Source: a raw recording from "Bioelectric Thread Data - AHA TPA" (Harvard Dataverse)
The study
Fibrin threads seeded with human iPSC-derived cardiomyocytes (WTC-GCaMP6f line) and 5% cardiac fibroblasts are meant to carry excitation between pieces of heart tissue. The collection was made to measure their electrical and calcium behaviour under different fabrication conditions.

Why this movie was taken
It is one of several repeated, non-independent trials on one thread, unpaced or paced at 0.5-2 Hz. Culture was RPMI/B27 (inferred from file names). Four panels show one field. Top: voltage-dye camera (di-4-ANEPPS), raw at left, -dF/F (0-2%) at right; motion and vibration dominate, so it is not a reliable voltage readout. Bottom: GCaMP6f, raw at left, dF/F (0-21.9%) at right, brighter for higher calcium. Change runs black-purple-orange-pale yellow against a running baseline (2 s top, 4 s bottom), lightly smoothed and damped in dim areas. Channel identities are inferred. Scale 60 µm per camera pixel, enlarged 2x (12 mm field logged). 409 frames of 20 ms, each averaged from 1 ms frames, cover the whole 0-8.18 s. Eight stimuli: first at 0.29 s, then every 1.000 s; site logged as "top right". Motion is uncorrected; edge flicker may be movement and glow beside tissue scattered light. Use of a contraction blocker is not recorded.

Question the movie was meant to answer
Does calcium in the thread change with 1 Hz stimulation, and if so, when and where along it?

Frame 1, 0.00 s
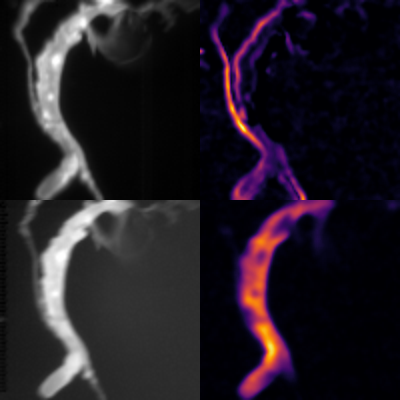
The system is a fibrin thread populated by human iPSC-derived cardiomyocytes and a few fibroblasts, intended to pass excitation along its length. In cardiomyocytes generally, an action potential opens L-type calcium channels, and the entering calcium releases more from the sarcoplasmic reticulum. Calcium binding to troponin C then drives contraction, until SERCA and sodium-calcium exchange clear it. Gap junctions pass depolarization to neighbouring cells, so a well-coupled thread should fire almost as one unit. GCaMP6f reports the calcium step, with some lag, and pacing at 1 Hz asks whether every part of the thread answers each stimulus.

The thread is already active: GCaMP6f is raised from the upper arch to the lower stump, 0.29 s before the first logged stimulus. The cells are partway through a beat, more likely one evoked before recording began than a spontaneous one, because two unpaced trials of this thread each hold only one beat in about 8 s. A single frame cannot show whether calcium is rising or falling. The signal peaks in the bend just above the fork, perhaps because cells there are denser, release more calcium or are at a different phase. The slender side strand shows almost no calcium change yet a strong voltage-camera signal. That fits a cell-poor strand swaying with the preparation rather than depolarizing, since its edges also flicker in unpaced stretches without any beat.

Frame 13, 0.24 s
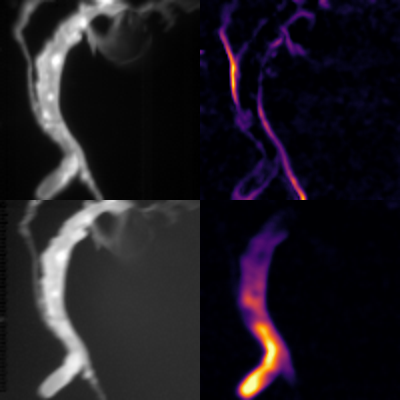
The thread is finishing one calcium transient in sequence rather than all at once. GCaMP6f falls in the upper arch throughout the interval, fastest-fading at its top end, while the lower stump climbs until about 0.20 s and then levels off; the bend above the fork brightens and stays high. Cells in the arch are therefore clearing calcium, presumably through SERCA and sodium-calcium exchange, while stump cells are still reaching their peak. This supports phase as part of the reason the bend stood out at the start.

The order fits excitation that travelled from arch to stump through gap junctions, with a lag of perhaps 0.2 s or more. Slower clearance in the stump could look similar. A spontaneous beat fits less well: in unpaced trials of this thread, beats start in the lower arch and spread both ways, so the top end would fire after the lower arch instead of clearing first. All this precedes the first logged stimulus, so that stimulus did not cause it.

In the voltage channel, signal shifts from one edge of the thread to the other around 0.12 s, which indicates sideways movement. The same fast sway occurs in unpaced stretches with no beat, so it is mainly vibration and not a sign of contraction or relaxation.

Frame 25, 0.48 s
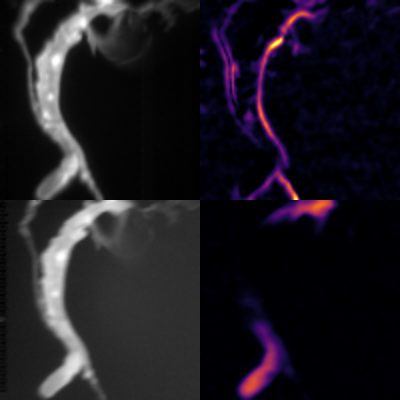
The thread starts a new beat at its upper end while the stump is still clearing the last one. GCaMP6f first rises there at about 0.36 s, some 70 ms after the first logged stimulus and near its logged site. It then brightens and spreads toward the arch through 0.48 s. This fits pacing that depolarizes nearby cardiomyocytes, with gap junctions recruiting their neighbours. The delay probably combines local conduction, calcium release and indicator lag. A coincidental spontaneous beat is unlikely, because this thread's rare unpaced beats start in the lower arch and reach the upper end late.

The visible front advances at about 2 cm/s if the logged 12 mm field spans the view, or half that if 60 µm is one camera pixel. That is slow for cardiac tissue and perhaps a sign of weak coupling, though young cardiomyocyte-seeded fibrin threads elsewhere conduct at about 4 cm/s (PMC6004416). Meanwhile calcium falls to near baseline in the arch, and last in the stump, extending the sequential recovery seen earlier.

The voltage channel's inner-edge signal appears along the arch before calcium rises there and strengthens over much of its length together, so it reports movement of the whole thread, mostly vibration, rather than a travelling action potential.

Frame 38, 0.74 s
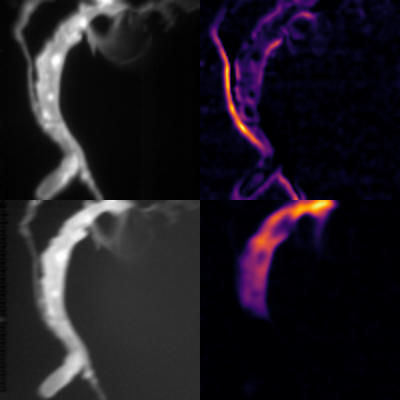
The thread is carrying the new beat downward from its upper end as a travelling calcium wave. GCaMP6f rises progressively through the arch, reaching its lower part by 0.74 s, while cells at the upper end climb until about 0.66 s and then hold near their peak. Cell-to-cell recruitment through gap junctions best explains this order. The front still covers about 2 cm/s, supporting the earlier slow estimate; weak coupling or immature sodium current could contribute.

Ahead of it, the bend and then the stump clear the previous beat, reaching near baseline by 0.74 s. The stump has not yet answered this beat, so whether excitation gets through remains open.

Two spots with bright resting fluorescence change less than surrounding tissue, perhaps because they contain dead or poorly responding cells.

Along the body of the arch, the voltage dye dims slightly (about 0.3-0.4%) in a band that moves down with the wave and just precedes the local calcium rise. The order fits depolarization triggering calcium release, although tissue movement cannot be excluded in so faint a signal. The edge signal that switches from inner to outer around 0.60-0.66 s is different: it belongs to a fast sway unrelated to the calcium front.

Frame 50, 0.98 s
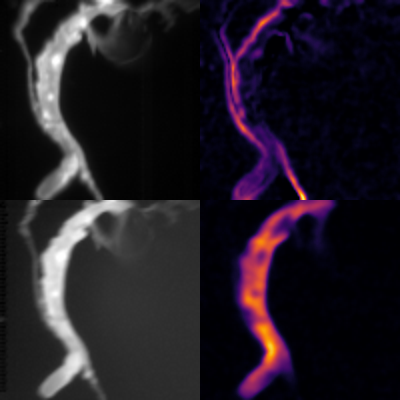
The thread carries the beat past the fork, so the lower stump does answer excitation from above. GCaMP6f rises through the bend at about 0.82-0.86 s and spreads down the stump by 0.90-0.94 s, roughly 0.6 s after the stimulus. The front advances at about 2.5 cm/s here without an obvious stall at the fork, as expected if gap junctions continuously link cells there. The faint voltage-dye dimming fills the lower arch and bend by 0.80-0.86 s and the stump by about 0.92 s, just ahead of calcium, as depolarization should.

Conduction takes so long that opposite ends are in different phases: upper-end cells start clearing calcium after about 0.78 s, while bend and stump cells are still loading it. Bend cells rise more steeply than arch cells, perhaps through more synchronous recruitment or stronger release.

The pattern now closely resembles 0.00 s, nearly one cycle ago, so the initial transient was probably an earlier beat of the same kind, most likely paced, because unpaced beats of this thread start elsewhere and are many seconds apart. The slender branch beyond the fork shows a strong voltage-channel signal but only faint calcium near its base, so that signal is probably sway.

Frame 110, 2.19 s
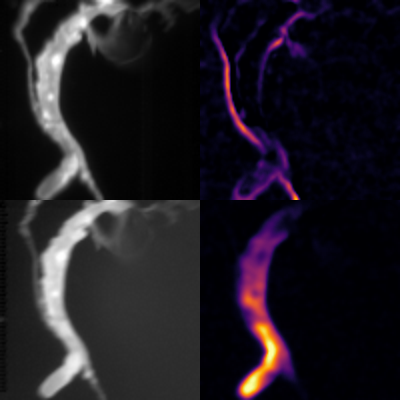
The thread answers the second stimulus with the same travelling beat as the first. GCaMP6f has nearly returned to baseline at the upper end by 1.18 s and is rising there again by 1.38 s, within about 90 ms of the 1.29 s stimulus. The wave then recruits the arch, bend and stump in the same order, and the stump is bright again at 2.19 s, as at 1.18 s. This repeat at the stimulus interval favours 1:1 pacing capture over a coincidental spontaneous beat, and weakens the idea of a separate stump pacemaker.

At 1.58 s the upper end is firing while the stump still clears the previous beat. Because the delay repeats, each region still gets about a second between beats. The mid-arch stays dimmer than the bend even as the wave passes, so local response size differs as well as phase, perhaps through cell density or calcium release.

Voltage-channel edges differ at matching calcium phases (1.18 and 2.19 s) because the thread sways about every 0.36 s, nearly three times per beat. The dye dimming within the thread body, by contrast, returns with this beat and again runs down the arch just ahead of calcium.

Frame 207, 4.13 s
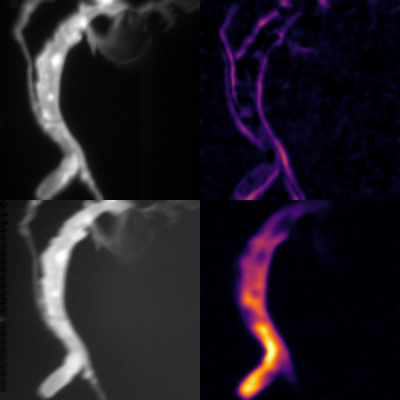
The thread answers two more stimuli with the same downward-travelling beat, so 1:1 capture is holding. After the 3.29 s stimulus, GCaMP6f appears at the upper end by 3.39 s, reaches mid-arch at 3.65 s, the fork by about 3.89 s and fills the stump at 4.01-4.13 s, still roughly 2-3 cm/s. Calcium is similar at matching points of successive beats (3.15 and 4.13 s). The brighter arch than at 2.19 s fits a slightly earlier sampling time after the stimulus, so these beats show no clear alternans or loss of capture.

Upper-end calcium stays raised for about 0.7 s, leaving only a short rest before the next beat. Slow reuptake in immature cardiomyocytes probably contributes, as does indicator lag. At 3.51 s the old transient is retreating down the stump while the new one enters the arch; by 3.77 s the tissue ahead of the front has cleared. That recovery probably lets cells fire again, though calcium cannot directly show electrical refractoriness.

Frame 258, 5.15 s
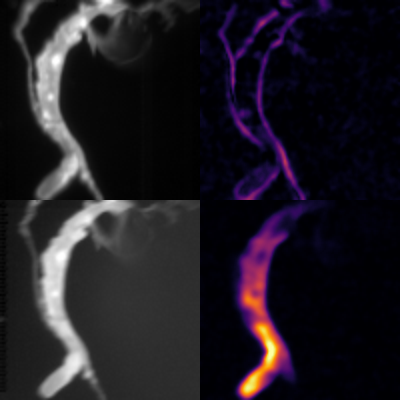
The thread answers the 4.29 s stimulus with a fifth captured beat and returns to almost the same calcium state one cycle later. GCaMP6f has cleared from the upper end by 4.29 s, is bright there again at 4.47 s, passes through the upper arch at 4.65 s, nears the fork at 4.81 s and has entered the stump by 4.97 s. By 5.15 s the stump is near its peak while the upper end is almost clear. Recovery thus follows excitation down the thread, with no sign of a block or a returning wave. The slightly dimmer arch than at 4.13 s fits sampling about 20 ms later in the cycle.

The two weakly responding spots persist in every beat, which points to fixed local features: perhaps dead cells, or static fluorescence that dilutes dF/F.

Voltage-channel edges match closely at 4.13 and 5.15 s, but this does not tie them to the beat: the thread sways nearly three times per second, so frames about one second apart can catch the same phase of the sway by chance.

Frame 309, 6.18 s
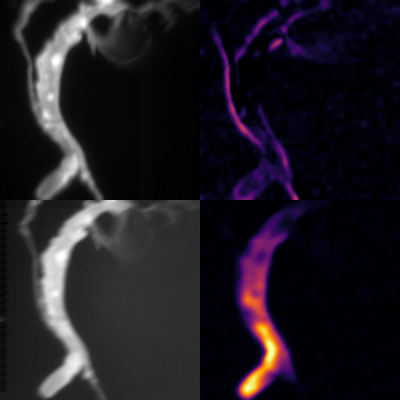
The thread answers the 5.29 s stimulus with a sixth captured beat. GCaMP6f is still low at the upper end at 5.33 s and bright there by 5.49 s. The wave is in the upper arch at 5.65 s, near the fork at 5.83 s and in the stump by 6.01 s. The unchanged timing and size argue against accumulating conduction fatigue or calcium-store depletion at 1 Hz; the slightly dimmer arch at 6.18 s fits sampling about 20 ms later in the cycle.

Slow conduction and a long transient together set the pattern. At 5.49 s quiet mid-arch cells separate the new beat from the old one fading in the stump, whereas at 6.01 s calcium is raised along the whole visible thread. Its ends would therefore probably contract out of step, with brief overlap.

The voltage channel loses most of its inner-edge arch signal at 6.18 s compared with 5.15 s although calcium matches. The sway, weaker and less regular from about 5.1 s, has simply reached another phase, so the edges say little about the beat. Inside the arch the dye still dims as the wave passes.

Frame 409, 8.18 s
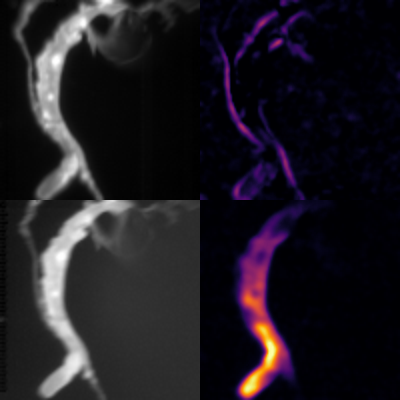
The thread answers the seventh and eighth stimuli (6.29 and 7.29 s) with the same travelling beat, so 1:1 capture holds to the end of the recording. For the seventh, GCaMP6f rises at the upper end by 6.40 s and in the stump by 6.98 s. For the eighth, it is absent from the upper end at 7.32 s, present by 7.44 s, reaches mid-arch at 7.70 s and the fork near 7.94 s, and brings the stump close to its peak by 8.18 s. That pattern nearly duplicates 6.18 s, sampled at the same time after a stimulus, so neither timing nor transient size drifts noticeably.

Calcium therefore does follow 1 Hz pacing, about 0.6 s later in the stump than at the upper end. The stump is nearly clear by 7.70 s, shortly before the next front arrives, which leaves little reserve for faster rates. Indeed, in a 2 Hz trial of this thread the cells answered only every second stimulus.

The voltage channel's inner edge still brightens and fades at vibration-like intervals. Only the faint dimming inside the thread keeps clear step with the beat, again leading the calcium rise.

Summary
The cardiomyocytes in this thread appear to relay each beat cell to cell, probably through gap junctions. Depolarization presumably triggers calcium entry and sarcoplasmic reticulum release, which GCaMP6f reports with some lag. A transient was already under way at 0.00 s, clearing from the arch while the stump was still loading. After the 0.29 s stimulus, calcium rose at the upper end by about 0.36 s, reached the lower arch by 0.74 s, passed the bend at 0.82-0.86 s and entered the stump by 0.90-0.94 s. The front moved at about 2.3 cm/s if the logged 12 mm field spans the view, or about 1.1 cm/s if 60 µm is one camera pixel. Recovery followed in the same order.

This sequence repeated after all eight stimuli, with beats about 1.00 s apart, near-constant delay and equal size at each site, and no dropped beat, alternation or reversal. Excitation therefore crosses the visible thread reliably but slowly, so its ends cycle out of phase. The voltage channel's bright edges mostly show a sway of about 2.8 Hz that also occurs without beats. Inside the thread, however, the dye dims by about 0.3-0.4% once per beat, roughly 30-50 ms before calcium rises in the arch, consistent with depolarization though not proof of it.

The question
Yes. Calcium changes along the main thread once per stimulus, with 1:1 timing throughout. It begins at the upper end, near the logged site, within about 0.1 s, then reaches the arch, bend and stump, the stump about 0.6 s after the stimulus. Frames at 0.48, 0.74 and 0.98 s show the spread; 2.19, 5.15 and 8.18 s show its repetition. The slender strand shows almost no calcium change. This movie alone cannot exclude a spontaneous rhythm near 1 Hz, but other trials of the thread make one very unlikely. Two unpaced trials held a single beat each in about 8 s, starting in the lower arch and spreading both ways, and at 0.5 Hz one beat from the upper end followed each stimulus at a similar delay. At 2 Hz only every second stimulus was answered. The trials are repeats on one thread, so they support causation here but say nothing about other threads.

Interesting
1. The front is slow, and the raised-calcium zone can span nearly the whole visible thread. Other cardiomyocyte-seeded fibrin microthreads conducted at about 4 cm/s after 7 days and 24 cm/s after 21 (PMC6004416). This thread conducted about 15% faster at 0.5 Hz than at 1 Hz, suggesting incomplete recovery between beats as well as weak coupling or low sodium current. I am confident it is slow, but unsure why. Motion-suppressed voltage mapping, connexin-43 staining and sodium-current or gap-junction modulation would test it.

2. Mid-arch cells reach only about 11% dF/F, against about 20% at the upper end and in the bend and stump, in every beat. Cell density, calcium release or static fluorescence could differ. Transients do not lengthen toward the fork: width at half height is 0.52-0.58 s everywhere. At 0.5 Hz they were wider (about 0.56-0.70 s) and larger, so at 1 Hz calcium probably does not relax fully and the running baseline hides the remainder. Absolute calcium calibration, caffeine-evoked release and cell-density staining would help.

3. The beat before the first logged stimulus has the same rhythm and direction as the paced beats. Because unpaced beats were rare and began elsewhere, pacing had very probably started before recording, although the trigger record does not show it. Recording through the onset and end of pacing would settle this.

